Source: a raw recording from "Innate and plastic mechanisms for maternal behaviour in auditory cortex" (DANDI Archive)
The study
Pup-naive virgin female mice can learn to retrieve isolated pups after co-housing with a mother and litter. The authors image calcium in excitatory or inhibitory neurons of female auditory cortex during pure tones, recorded pup calls and altered calls, to ask how much sensitivity to pup calls is innate and how experience and oxytocin shape it.

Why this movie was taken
It is one of many recordings in a collection comparing sound responses before and after co-housing. This one is the baseline of a naive virgin (C57BL/6), with pitch-shifted versions of a pup call played; the session name suggests shifts of 3, 6 and 9 semitones. Sound times are not stored, so no change can be matched to a sound. One grey panel shows in vivo two-photon imaging of a calcium indicator (type not recorded) in inhibitory neurons; a cell brightens as calcium rises with firing. The clip is 59.14 s, 232 frames at about 3.9 per second, from raw frames 296-529 of 980. Frames are a running mean of 3 (0.8 s), lightly smoothed and enlarged 1.5-fold, with fixed contrast (gamma 0.85). Brief events are blurred in time; motion and bleaching are uncorrected. Scale is not recorded; orientation may be rotated or mirrored. The clip was not chosen for its content and may be uneventful.

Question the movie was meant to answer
Do inhibitory neurons in a naive virgin's auditory cortex change in brightness while pitch-shifted pup calls are played, and if so which cells and when?

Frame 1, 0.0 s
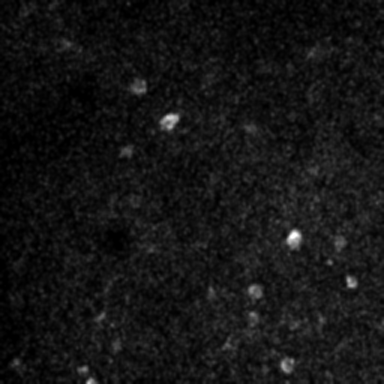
Inhibitory neurons of the auditory cortex are scattered here among excitatory cells that carry no indicator and so stay unseen. In cortex generally, GABA-releasing interneurons are roughly a fifth or less of neurons, which fits the dozen or so separate somata, with wide dark tissue between them. Sound reaches such cells through thalamic and local excitatory inputs; when they spike, calcium enters through voltage-gated channels, binds the indicator, and is cleared over about a second. Their GABA then limits how strongly, and for how long, neighbouring excitatory cells answer a call. Shifting a pup call's pitch asks how tightly this inhibition is tuned before any maternal experience.

At this moment two neurons stand far above the rest: an oval, slightly irregular soma and a compact one some distance away. Several others are moderate, and many are barely above the faint neuropil. The oval cell and some dimmer ones have a darker interior, as expected if the indicator is kept out of the nucleus. One frame cannot separate firing from high indicator expression or a better focal position, so the two bright cells may be active or simply well labelled. Each cell's own later changes will be the useful evidence.

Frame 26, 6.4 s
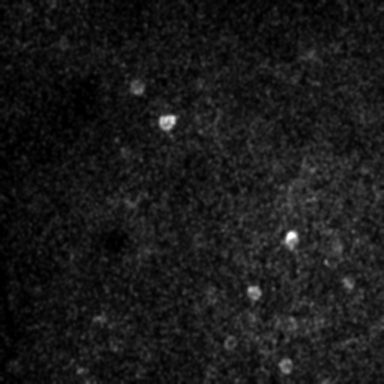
A few inhibitory neurons probably fire briefly in the first two seconds and then quieten together, and a wider rise begins as the interval ends. The compact, right-edge and uppermost neurons all brighten until about 1 s and fade by about 3.5 s. The right-edge cell loses half its gain in roughly 1.3 s, a speed that suits calcium clearance after a short burst. The cortex slips sideways by about a tenth of a soma width at 0.3–0.5 s, just before this. Movement is known to activate some auditory-cortex interneurons (PMC6751373), so it could have driven them, although a brief change of focus could add to the gain.

The right-edge neuron partly recovers by 5.6 s, and the round neuron in the lower group brightens slowly from 2 s. Small changes in the outline of dim cells, such as a faint ring near the lower group, are close to photon noise and are weak evidence of a new depth. The neuropil stays flat until about 6 s. It then brightens around the compact neuron, where fine threads emerge by 6.4 s, which may be the first sign of shared input to labelled dendrites.

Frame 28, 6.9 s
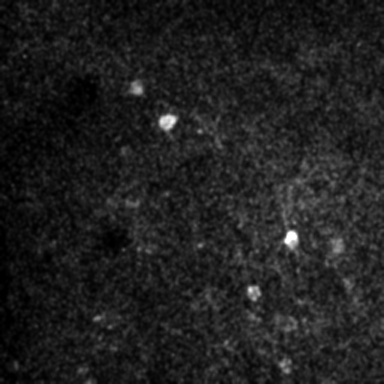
Calcium probably enters the fine processes of inhibitory neurons across the whole field at once. Within half a second the neuropil between somata becomes about half as bright again as it was before 6 s. It gains in every part of the field, most strongly around the compact neuron, while the unlabelled vessel shadows stay dark. A shift in depth would be expected to brighten some places and darken others, and the somata barely move sideways. Synchronous input, such as a sound arriving through the thalamus, explains a rise this broad and quick. Sounds can also evoke small movements and arousal that drive cortex widely (PMC9905016), and without sound times these cannot be separated.

The somata join selectively. The compact neuron brightens progressively, together with a thin process above it, probably a dendrite in which calcium rises too. A blurred neuron beside it becomes distinct and the uppermost soma starts to brighten, whereas the right-edge neuron stays weak. A decay over about a second would support a calcium signal.

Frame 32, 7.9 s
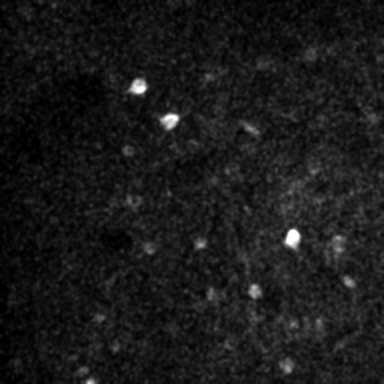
The shared calcium rise in fine processes is already ebbing, while several inhibitory somata reach their own peaks. The neuropil is brightest at 6.9–7.2 s and has lost about two thirds of its gain by 7.9 s, a decay fast enough for calcium clearance after one brief volley. The fine texture between cells is largely preserved as it falls, so much the same tissue is probably in view throughout.

The uppermost neuron triples in brightness over the second and is still rising. The oval neuron peaks near 7.4 s, the blurred neuron beside the compact one at 7.2 s, and a short rod-like profile beyond the oval cell, perhaps a dendrite or a grazed soma, appears at about 7.2 s. The compact neuron saturates on this display, and its thin process fades before its soma, as faster clearance in a thin dendrite would allow. Different cells therefore respond by different amounts and at different speeds. Thin corners on the oval neuron and sharper small somata would follow from added calcium as readily as from a slightly changed section.

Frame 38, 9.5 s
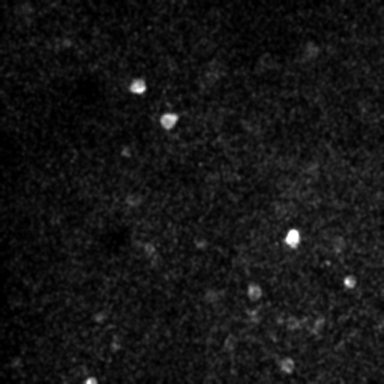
The inhibitory neurons now relax at different rates, as expected when calcium clears from cells that fired by different amounts. The neuropil is back at its starting level by about 9.2–9.5 s, the oval neuron loses its gain over the same period, and the rod-like profile and the neuron beside the compact one fade too. The uppermost neuron lasts longer, peaking at 8.7 s and still bright at 9.5 s. The compact neuron is widest at 8.7 s and then narrows, but it is saturated on this display, so its true peak cannot be judged. Its thin process flickers back weakly at 8.4–8.7 s, too briefly to carry much weight.

The right-edge neuron takes a different course, brightening from about 8 s to 9.2 s after showing nothing at the neuropil peak. Such a late rise is too slow to be the indicator's delay alone. It could reflect input that arrives later, release from inhibition by neighbouring interneurons, or arousal following the stimulus. A small change of depth may add to single cells, but it is not needed for this ordered decay.

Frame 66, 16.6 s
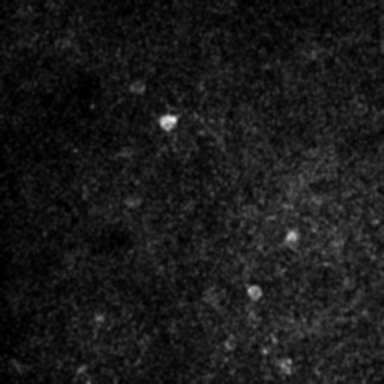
The inhibitory neurons return toward rest over these seven seconds, probably as firing tapers, with one brief movement on the way. The uppermost soma loses half its gain by about 10.2 s and is near rest by 12.8 s. The right-edge and compact neurons hold much of their signal until about 11.8 s and then drop by 12.8 s. These falls last longer than clearance after one brief burst, so some firing probably continued. In other cortex, locomotion raises activity in several interneuron classes (PMC5030095), so arousal could sustain it.

At 12.8 s the round neuron dims with the compact one and recovers within half a second, which is better explained by a short movement than by calcium. The compact neuron also regains a little signal by 15 s, while the right-edge cell continues down. The oval and lower-edge neurons keep their signal overall, so bleaching or lasting defocus is unlikely. From about 16.4 s the neuropil brightens again around the compact neuron and beyond, the possible start of a second volley into fine processes.

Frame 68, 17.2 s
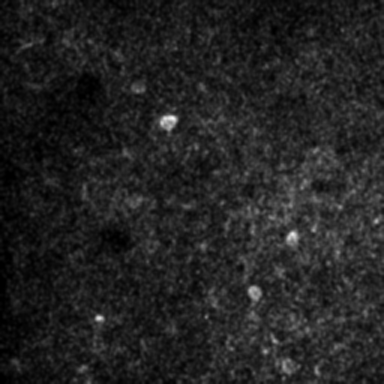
A second surge of calcium sweeps the fine processes of inhibitory neurons, 10.2 s after the first one began. The neuropil brightens by about 70 per cent within half a second, in every part of the field and again most around the compact neuron. The somata do not slide, and vessel shadows remain dark. Shared synaptic input to labelled dendrites, spikes in labelled axons, or both could produce it; the threads and bright points that emerge are probably segments of such processes that now hold more calcium.

The large somata hardly join in yet. The compact and uppermost neurons gain little, and the oval neuron none. Input can raise dendritic calcium without strong somatic spiking, and other inhibitory cells may also hold these somata back. The exception is the small lower-left profile, which doubles in brightness between 16.6 and 17.2 s, in step with the neuropil, and is a good candidate for a responding cell or process. A change of depth could redraw single outlines, but would not be expected to raise the whole field together.

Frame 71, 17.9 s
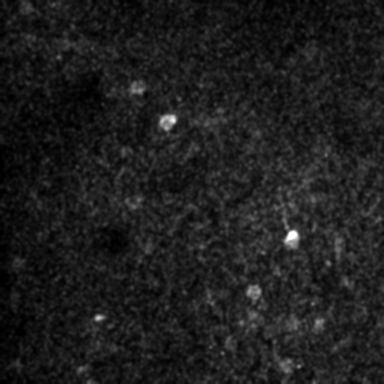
The compact neuron now answers, about half a second after the fine processes around it. Its soma brightens at each step from 17.4 s, and its thin process is visible by 17.7 s and joins the soma clearly by 17.9 s. Spikes that raise calcium in the soma and the base of a dendrite would produce this pair of changes, which also accompanied the first surge near 7 s. Averaging over 0.8 s stretches any abrupt onset into a ramp, so the true delay may be shorter.

The neuropil passes its peak at 17.2–17.4 s and has lost about half its gain by 17.9 s, and the small lower-left profile fades with it. Neuropil and profile therefore share a brief time course, while the compact soma follows more slowly. The uppermost neuron rises only slightly, far less than in the first surge, so the same cell does not respond equally each time. Small changes in the outlines of the round and lower cells are too noisy to indicate a new depth.

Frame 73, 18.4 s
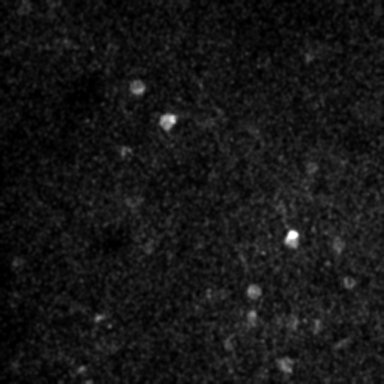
The brief calcium surge in fine processes is over, but the compact neuron keeps its signal. The neuropil is back at its resting level by 18.4 s, having halved in about a second, and the small lower-left profile is nearly back too. The compact neuron's process fades by 18.4 s while its soma stays bright. Thin dendrites clear calcium faster than a soma because of their large surface for their volume, and further firing could also prolong the somatic signal.

The uppermost neuron reaches a modest peak at 18.4 s, less than a quarter of its gain after the first surge. A soma near the right edge appears as a dim ring, as expected when a cell with an indicator-poor nucleus gains a little cytoplasmic calcium, and the small cell below the round neuron brightens slightly. Such uneven recruitment could reflect different sounds on successive presentations, or a different brain state. The round neuron looks more evenly filled for a moment, but at this noise level that is weak evidence of a changed depth.

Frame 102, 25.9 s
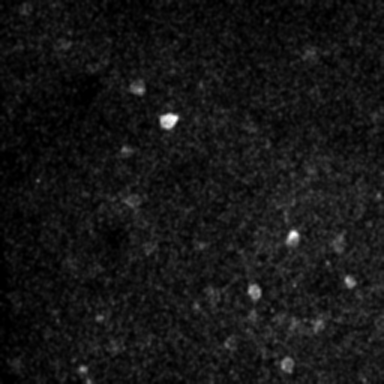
The oval neuron raises its signal over several seconds, probably through prolonged firing, before a true movement interrupts it. It brightens from about 19.5 s to a peak at 23 s, and the round neuron rises with it. Such a slow gain suits a raised state of arousal better than a reply to one short call. The cell between the compact and right-edge neurons brightens into a ring and fades again within about a second around 23 s, as a calcium transient would. The neuropil rises only slightly.

The compact neuron falls by half within about a second of 20 s and then sinks further. The small soma below the oval neuron has a brief peak at 20 s, as does the right-edge neuron. Near 24.1 s the oval, round, compact and right-edge cells dip together as the neuropil darkens, the cortex slips sideways, and all recover by about 25 s. Loss of signal everywhere at once is what a movement out of focus should look like. The compact and right-edge cells then rise above their earlier level, so the movement may also have aroused them.

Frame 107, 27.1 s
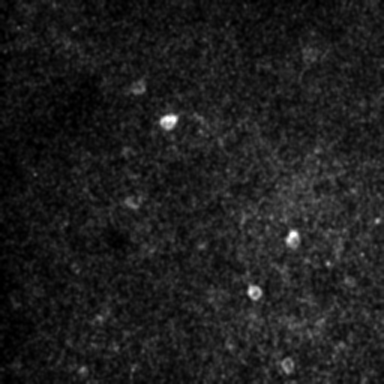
Calcium surges through the fine processes of inhibitory neurons a third time, again about 10 s after the last. From 26.6 s the neuropil brightens by roughly half, in every part of the field and most around and above the compact neuron. The interval matches 40 imaging frames. Two recordings of another mouse hearing pitch-shifted calls show surges at the same frame phase, with some cycles weak or absent, whereas tone recordings lack this rhythm. A repeated sound locked to the imaging is therefore the likeliest driver, acting through auditory input, sound-evoked movement or arousal.

The compact neuron rises with the neuropil this time, and the round neuron brightens as a sharp ring, as expected if calcium rises in cytoplasm around an indicator-poor nucleus. Part of the round cell's gain is neuropil light overlying it. The right-edge neuron moves the other way and fades to a remnant, so its earlier activity is ending or is being suppressed by other interneurons. The oval neuron changes little, which suggests that the surge does not recruit all inhibitory cells.

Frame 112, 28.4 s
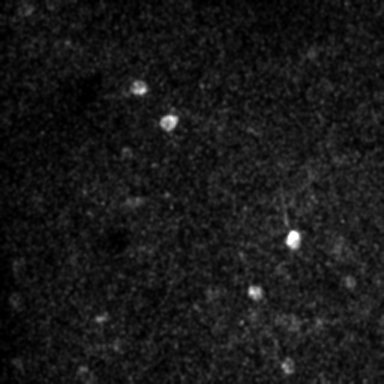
The compact and uppermost neurons follow the surge as the fine processes quieten, repeating the order seen near 7 s. The neuropil peaks at 27.4 s and has lost about three quarters of its gain by 28.4 s. Over that second the compact neuron fills out and its thin process becomes clear by 28.4 s, as expected if spikes raise calcium in soma and proximal dendrite. The small lower-left profile peaks at 27.9 s and is already fading, close to the neuropil's time course as it was near 17 s.

The uppermost soma stays faint until 27.7 s and then brightens steadily, so its calcium rises only after the neuropil peak. A delay of a second is long for direct thalamic drive alone and suggests recurrent input, a later part of the sound, or arousal. The cortex slips sideways slightly near 28.2 s, so some movement accompanies these cells' rise, and it could be either a cause of their firing or a consequence of the same stimulus. The oval neuron dims a little and looks more open, with no sign of recruitment.

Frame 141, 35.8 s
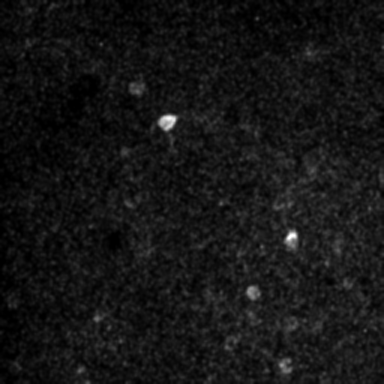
Three inhibitory neurons probably fire in turn after the surge and then fall quiet. The uppermost neuron peaks at 29.4 s, the compact one is saturated from about 29 to 30.5 s, and the right-edge cell brightens sharply after 28.4 s to peak at 30 s. The right-edge cell then loses half its gain in about a second, as calcium clearance would allow, and reaches a remnant by 33 s. The uppermost neuron takes nearly two seconds to halve, so its firing probably tapered. The compact neuron's process fades by about 30.5 s, before its soma, as faster clearance in a thin dendrite would allow.

The oval neuron also gains signal, from 29 s to 30.5 s, and keeps much of it, while the neuropil makes only a small second rise near 29.7 s. Near 32.5–33 s the round neuron dips and recovers within a second as the compact cell reaches a low, which suggests a brief movement rather than firing. Apart from that dip, the round and lower-edge cells stay visible, so a lasting change of depth is unlikely to explain the trio's rise and fall.

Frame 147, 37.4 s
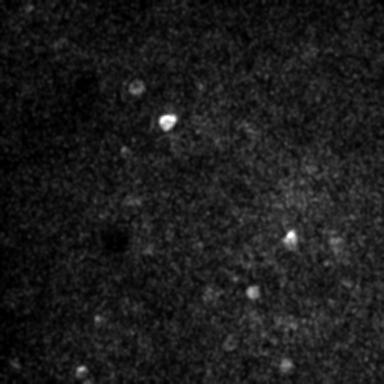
A fourth surge of calcium begins in the fine processes of inhibitory neurons, on the same ten-second schedule as those near 7, 17 and 27 s. Neuropil brightens from about 37.1 s, over the whole field and most above and around the compact neuron. The repeat at nearly equal intervals is better explained by a timed sound than by drift, although a sound can move and arouse the animal as well as excite its auditory cortex.

The cell at the lower-left edge leads it. It brightens from about 36.5 s and doubles by 37.1 s, at least half a second before the neuropil peaks, and keeps a similar outline. Its early start suggests spontaneous firing rather than a response, while the separate small lower-left profile that joined earlier surges has so far changed little. The compact neuron sinks to a low at 36.9 s and then recovers as the neuropil rises, as near 27 s. The right-edge neuron stays faint, and the round and lower-edge cells look more evenly filled only against a brighter background.

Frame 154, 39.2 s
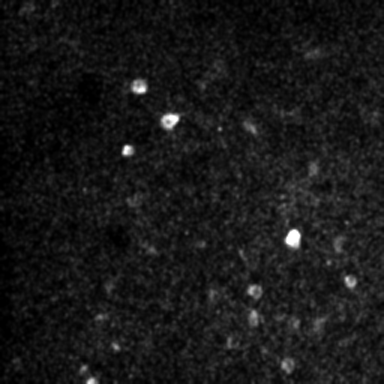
The surge in fine processes fades while a sequence of inhibitory somata lights up behind it. The neuropil peaks at 37.6 s and has lost about two thirds of its gain by 38.7 s. The neuron beside the compact one brightens with the neuropil, peaks near 38.1 s and fades over the next second. The compact neuron fills out to saturation, the uppermost neuron rises until the interval ends, and the small soma below the oval neuron doubles in brightness after 38.7 s without moving. The right-edge neuron is last, still faint at 38.4 s and rising clearly by 39.2 s.

This order, from neuropil to early cells to late ones, resembles the one after the first surge and suggests that input spreads through inhibitory cells over one to two seconds. The cortex slips sideways by less than a tenth of a soma width near 38.1–38.7 s, so a movement accompanies it and may help drive the later cells. At the lower-left edge one cell fades as its neighbour at the border brightens. Exchanges between adjacent cells like this need not imply a new depth.

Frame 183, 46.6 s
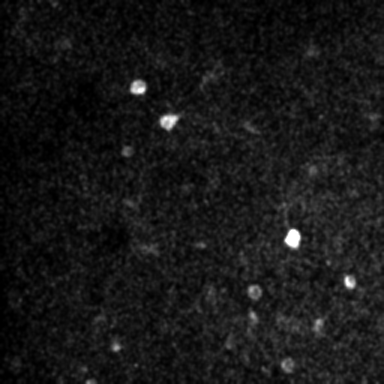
The right-edge inhibitory neuron probably fires for many seconds. It brightens from about 38.7 s to a plateau at 40.2 s and is still bright at 46.6 s, apart from a short dip. The compact and uppermost neurons decline from about 41.5 s, so the cells do not share one level of activity. The small soma below the oval neuron loses its signal between 39.5 and 41.2 s while staying round, and the cell at the lower-left border does the same, as calcium clearance after a burst would allow. A small neighbour in the same corner rises, falls and rises again on its own schedule.

Near 44.3 s the cortex slips sideways and the right-edge, compact, oval and round neurons dip together, a true movement outside the ten-second rhythm. About a second later the compact and uppermost neurons brighten strongly, the compact cell's process reappears, and the neuropil makes a modest rise at 45.3–45.8 s. Movement is known to activate some auditory-cortex interneurons (PMC6751373), so this looks like activity linked to movement or arousal, although return of focus contributes to the first part of the recovery.

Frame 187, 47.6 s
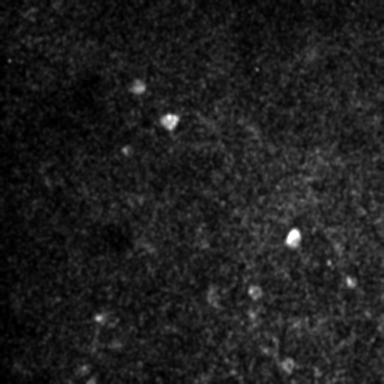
The fifth surge of calcium begins on schedule, about 10 s after the last, while three active inhibitory somata lose signal. Neuropil brightens from about 47.2 s across the whole field, most above and around the compact neuron, and is up by a third at 47.6 s. The small lower-left profile doubles in brightness in the same half second, with a faint process below it, as it did near 17 s. Its repeated timing with the neuropil makes it the most consistent responder so far, and a process that brightens with its soma fits calcium entry.

The uppermost and right-edge neurons dim steadily from about 46.9 s, and the compact neuron begins to leave saturation. These falls start slightly before the surge, so they may simply be the end of the activity that followed the movement at 44 s. Inhibition between interneurons could hasten them, since neighbours are being excited at that moment. Regular timing, despite movements that occur at other times, favours repeated sound over a slow drift of the tissue as the driver.

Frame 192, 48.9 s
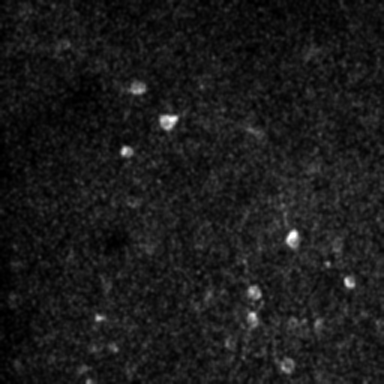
The brief responders peak and fade with the fifth surge, and slower inhibitory cells follow. Neuropil is brightest at 47.9–48.1 s and has lost about three quarters of its gain by 48.9 s. The small lower-left profile peaks at 48.1 s with a thin process below it and halves in under a second, as calcium clearance would allow. It has now risen with each neuropil surge in the clip, strongly in some and weakly in others.

The small soma below the oval neuron brightens from 48.4 s and the cell below the round neuron does so too, both after the neuropil peak, as near 39 s. The right-edge neuron stops falling and begins to recover. The compact neuron keeps losing signal, although its process shows faintly at 48.6–48.9 s, so this surge does not clearly recruit it. A cell that had just been highly active may respond less, or the sound may differ from earlier ones. The faint rod-like profile beyond the oval neuron is visible again.

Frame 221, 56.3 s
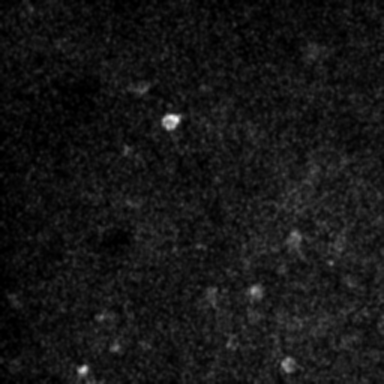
Most active inhibitory neurons wind down over these seven seconds, and one cell fires separately. The small somata below the oval and round neurons peak near 49.7 s and fade by about 51.5 s, as calcium clearance would allow. At 49.9–50.2 s the cortex slips sideways and the compact, uppermost and right-edge neurons dip together, a movement unrelated to the ten-second surges. The right-edge neuron then brightens to a peak at 50.9 s and loses half its gain in about a second, so it probably fired just after the movement, with some contribution from regained focus. The compact and uppermost cells recover less and then sink slowly. All three are remnants by 56.3 s.

The lower-left edge cell gives the clearest isolated transient of the interval. It is steady until 54.8 s, more than doubles by 55.3 s, peaks near 55.6 s and is already falling at 56.3 s, with no matching change in its neighbours or the neuropil. That fast rise and slower decay fit a burst of spikes outside any surge. The oval, round and lower-edge cells persist, which argues against bleaching or lasting defocus. Another brief sideways slip comes at 56.1–56.3 s.

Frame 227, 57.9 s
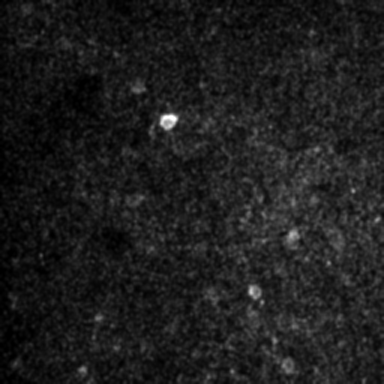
The sixth surge of calcium starts in the fine processes of inhibitory neurons, again about 10 s after the last. Neuropil brightens from about 57.4 s over nearly the whole field, most above and around the compact neuron, and fine threads and bright points stand out within it, as expected of labelled dendrites and axons filling with calcium. The sideways slip near 56.3 s has ended by then and the somata are steady, so that movement does not itself produce the neuropil rise.

The large somata join little so far. The compact neuron regains a little signal by 56.8–57.4 s, probably as focus returns, and is still dim. The uppermost neuron gains slightly, the right-edge neuron stays a remnant, and the round neuron brightens modestly as a ring, partly because of the brighter neuropil around it. The oval neuron's rim also brightens, with a short process beside it. The lower-left edge cell completes the decay of its earlier burst, losing most of its signal by 57.4 s while keeping its outline, which supports calcium clearance over loss of focus.

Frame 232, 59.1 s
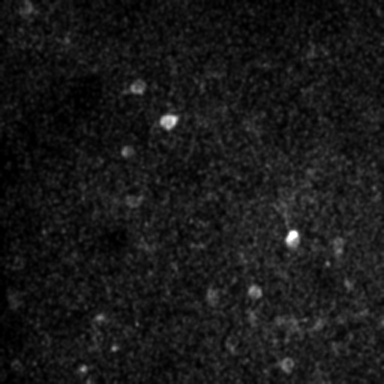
The sixth surge ends as the compact neuron answers it, about a second behind the fine processes. Neuropil peaks at 58.1–58.4 s and has lost most of its gain by 59.1 s. The compact neuron brightens from 58.4 s, first in the cap facing its thin process, which joins the soma by 58.4–58.6 s. The same pair brightened late in the surges near 17 and 28 s. Spikes that raise calcium in soma and proximal dendrite explain this, although the clip ends before any decay.

Other cells join weakly: the uppermost soma gains a clearer outline and the small soma below the oval neuron emerges by 58.9 s, at the phase seen near 39 and 48 s. The right-edge neuron does not respond, and the oval and round cells lose signal as the neuropil fades.

The clip therefore shows six neuropil surges about 10.2 s apart, most likely driven by the repeated sounds, with different inhibitory somata following on different cycles. Sound times would be needed to confirm this and to assign any response to a pitch shift, and body tracking to separate hearing from sound-evoked movement.

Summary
Inhibitory neurons of auditory cortex receive sound-driven excitation and release GABA, which restrains neighbouring cells. Here their fine processes surge with calcium six times, starting near 6.4, 16.6, 26.6, 37.1, 47.4 and 57.4 s. In each surge the neuropil brightens by roughly 40–70 per cent across essentially the whole field within about a second and decays by half in about one second more. Tissue texture, soma outlines and vessel shadows are largely preserved, so a shift in depth does not explain it. Some somata follow: the small lower-left profile rises with the neuropil, the compact and uppermost neurons usually reach their peak one to two seconds later, and the right-edge neuron later still.

Other changes fall outside this rhythm. Brief movements near 12.8, 24, 33, 44, 50 and 56 s make several somata dip together, and those near 24, 44 and 50 s are followed within one to two seconds by brightening of some cells. The lower-left edge cell has an isolated transient at 55–57 s. The oval, round and lower-edge neurons persist, which argues against bleaching.

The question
Yes, inhibitory neurons change in brightness, and the neuropil does so on a strict schedule of about 10.2 s, or 40 imaging frames. Two recordings of another mouse hearing pitch-shifted calls have surges at the same frame phase, with some cycles weak or absent, and tone recordings lack that rhythm. Sound-locked activity is therefore likely, though sound times are missing. The small lower-left profile is the most consistent follower, strong at 17, 28 and 48 s and weak otherwise. The compact neuron rises after five of the six surges; in the fifth it was already saturated and fell. The uppermost neuron responds strongly near 7, 28 and 38 s, and the right-edge neuron peaks about three seconds after several onsets. Nothing here shows tuning to pitch shift, because which sound was played each time is unknown. Movement or arousal evoked by the sounds could contribute to all of this.

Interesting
1. The neuropil surges probably reflect input to, or spiking in, inhibitory dendrites and axons, driven by each sound. They could instead follow small movements and arousal that sounds evoke, as shown in other cortex (PMC9905016); tones alone can trigger whisking and modulate auditory cortex (PMC13326863). I favour sound locking with high confidence, but hearing over movement only moderately. Sound times, silent trials, and pupil and whisker tracking would decide.

2. Somata follow the neuropil by different delays, from almost none in the small lower-left profile to about three seconds in the right-edge neuron. Late cells could answer later parts of the call, escape inhibition from earlier ones, or respond to arousal. Confidence in the order is moderate, because six cycles are few. Faster imaging of many trials with interneuron types identified would test it.

3. The same neuron responds unequally: the uppermost neuron gains greatly near 7 and 38 s but little near 17 and 58 s. Different pitch shifts or different brain states could cause this, and the right-edge and compact cells' activity after the movements near 24 and 44 s shows that state may matter. Confidence in a cause is low. Sorting trials by sound and by movement would separate the two.

